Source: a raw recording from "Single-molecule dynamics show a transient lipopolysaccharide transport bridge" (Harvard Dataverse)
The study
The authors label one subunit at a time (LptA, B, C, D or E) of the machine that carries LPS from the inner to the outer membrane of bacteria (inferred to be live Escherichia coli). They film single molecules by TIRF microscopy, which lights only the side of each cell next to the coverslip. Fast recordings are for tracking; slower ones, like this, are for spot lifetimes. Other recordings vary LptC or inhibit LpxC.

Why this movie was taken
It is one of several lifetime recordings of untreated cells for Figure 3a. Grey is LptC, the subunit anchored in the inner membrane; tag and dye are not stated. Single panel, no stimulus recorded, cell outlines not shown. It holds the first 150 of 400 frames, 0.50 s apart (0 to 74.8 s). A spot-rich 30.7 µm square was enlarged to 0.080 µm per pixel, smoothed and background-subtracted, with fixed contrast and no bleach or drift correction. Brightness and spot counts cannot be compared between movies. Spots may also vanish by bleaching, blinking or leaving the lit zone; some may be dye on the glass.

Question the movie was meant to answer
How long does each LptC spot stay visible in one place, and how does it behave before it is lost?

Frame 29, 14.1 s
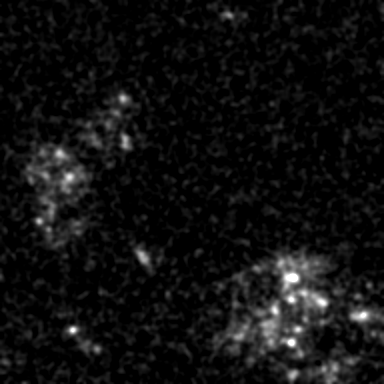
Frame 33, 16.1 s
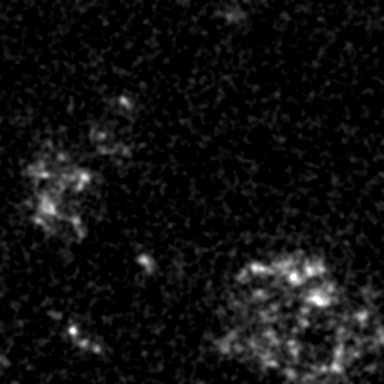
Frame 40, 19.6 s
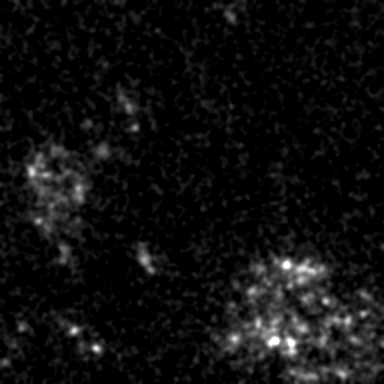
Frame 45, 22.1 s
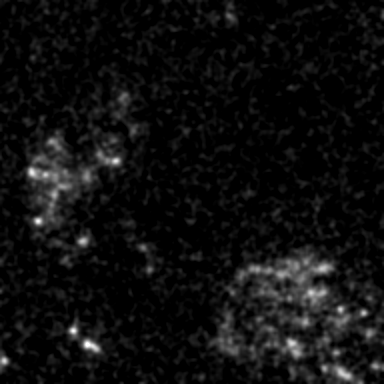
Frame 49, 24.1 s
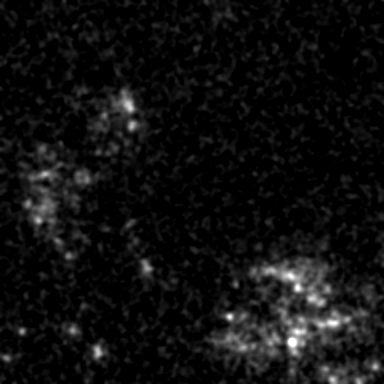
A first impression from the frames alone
LptC holds fall on a recurring ladder of sites, about one cell width apart. Seen: at 44.7 s about six LptC spots form a line with steps of roughly 0.8 to 1 µm. Several rungs at nearly the same places are lit again at 51.2 s, and the top two plus a lower one at 65.8 s. The second rung is also lit alone near 14-16, 23, 48.7, 53.2 and 60.7 s. At other times streaks and rows run roughly across this line (24.1, 48.7, 60.7 s). Known: E. coli is a little under 1 µm wide. Inference: the ladder may cross several cells lying side by side, with one reused site in each, perhaps where poles or division sites line up. The notes read the 44.7 s row as one cell; the recurrence and cross-running streaks make that less certain. Aligned preferred places in neighbouring cells would be unexpected for randomly placed bridges. By-eye readings from sampled frames; crowding can create chance lines.

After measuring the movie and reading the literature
Ladder of LptC spots crosses neighbouring packed cells
The evenly spaced row of LptC spots is real, but the same spacing fills almost the whole patch because it is the width of bacteria lying side by side; whether favoured sites line up between cells is not established.

Two tests this claim needs could not be run or failed. Cell outlines or a septum marker are not in the data, and the test used in other movies missed every planted ladder (0 of 48). Whether sites line up between cells is therefore unproven.

The ladder itself is there. In frame 90, eight spots run from y 263 to 364 in adjacent steps of 0.7-1.0 µm, and many of the same rungs are lit in frames 103 and 132. Drift is under one pixel, frames do not repeat, and no bright camera column lies there.

The spacing is ordinary. Counting each track once, 15 of 16 strips across the patch have a period of 0.84-1.0 µm. The time-SD image shows elongated rows crossing the ladder. I infer rod cells packed side by side, as E. coli daughters are known to lie on agar (PMC2818839). An earlier image-based pitch test found this in 0 of 13 strips; it was dominated by bright spots and filtered close to the pitch.

The remaining question is register. The busiest position lies within 4 px of one line in 5 of 6 central rows and 7 of 11 rows, but in only 4, 4 and 5 of 11 in successive thirds. Shifted rows give p = 0.005, and the column is the strongest of 134 overlapping windows. Against it, the first third is not significant, distinct visits are not aligned (p = 0.38, 0.77), and removing the longest track per row weakens it (p = 0.14, 0.055), though that step removes the peak itself. Random planted sites pass the same test in 11% of trials, so its p values are optimistic. Replacement within the same cell row gives p = 0.10 and 0.21. Rungs also light independently. A few persistent or re-lit spots near one line by chance is my default reading, not a shown cause; illumination, poles and midcell remain open.

Processing could contribute. Time averaging lets one long spot dominate a row, which is why dwell-weighted and visit-counted results differ. The spot-rich crop and the noticed column make selection likely, and only 150 of 400 frames were seen. Enlargement, smoothing and a static smooth background would not by themselves create rows at cell pitch (inference).

Two earlier neighbour tests are withdrawn because their axes were swapped. The source paper could not be opened. LPS transport at midcell during division is reported, so division zones in register stay possible, on one column in one movie.

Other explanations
1. Division or midcell sites in register, about 15%. For: circular-shift test on dwell-weighted profiles, p = 0.0046 (6 rows) and 0.005 (11 rows); it holds without frames 80-107 (p = 0.003-0.004), in frames 51-100 (0.008, 0.021) and 101-150 (0.002, 0.010); strongest of 134 overlapping windows. Against: frames 1-50 (p = 0.38, 0.23); counting visits (p = 0.38, 0.77); dropping the longest track per row (p = 0.14, 0.055) or two (0.39, 0.56), a harsh step because it removes the peak. Rows planted with random sites also gave p < 0.05 in 19 of 180 trials (11%), so these p values are optimistic; aligned planted sites were found in 0, 2 and 41 of 60 at dwells of 10, 20 and 40 frames. With replacements inside the same cell row, p = 0.10 (lower ladder) and 0.21 (whole ladder), an insensitive test. The needed tests, cell outlines or a septum marker, cannot be run.
2. Poles or cell-cell junctions in register, about 10%. Some rows have gaps near x 275-286 and 311-317 flanking the rungs, but cell ends are ambiguous.
3. Brighter illumination or closer contact, about 15%. Spots at x 284-296 have median 61-65 against 50-57 elsewhere, which the long spots themselves could cause; not separated.
4. Persistent non-LptC emitters or stuck dye at the strongest rung, y 342; not separable here (within the remaining 10%).
5. Camera column, drift or repeated frames: not supported. One long cell carrying the row: against the crosswise rows.

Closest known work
PMC2818839 (opened), the nearest: E. coli daughters on agar slide side by side into parallel arrays (79 pairs, 95.2%, wild type, its Table 3). Same: side-by-side packing. Differs: no Lpt, no single molecules. What is left as new is only the possible register of LptC sites between cells, which is not established.
PMC11898776 (passages read): LPS transport is dispersed along the body, at midcell during division, not at old poles. Differs: bulk lectin label, no LptC sites, no neighbour alignment.
PMC8620860 (opened): BAM foci along the wall, enriched at midcell from about 40% of the cell cycle. Differs: another machine, by immunolabelling.
PMC5147803 (search result only): confined mobility of TonB and FepA.

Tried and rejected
Checks (orientation-corrected neighbour tests) are withdrawn: the library version swapped the axes, so cells in the ladder box were read as vertical. A check repeats them with correct axes: lower ladder p = 0.10, whole ladder 0.21, left of ladder 0.82, right 0.17, two left patches 0.47, whole main 0.27. Planted ladders were still missed (0 of 48), so the test lacks power.
Axis-aligned pair test: 21 pairs against 15.3 (p = 0.09) at dwell >= 6 frames; p = 0.35 at >= 4 and 0.40 at >= 8; outside the ladder column p = 0.06 at >= 6.
Midcell test in isolated cells: only 7 LptC cells and 6 long tracks; too few.
Deconvolution and long-axis profiles did not give reliable cell ends.
Image-autocorrelation pitch test failed in 0 of 13 strips and was replaced by a check.

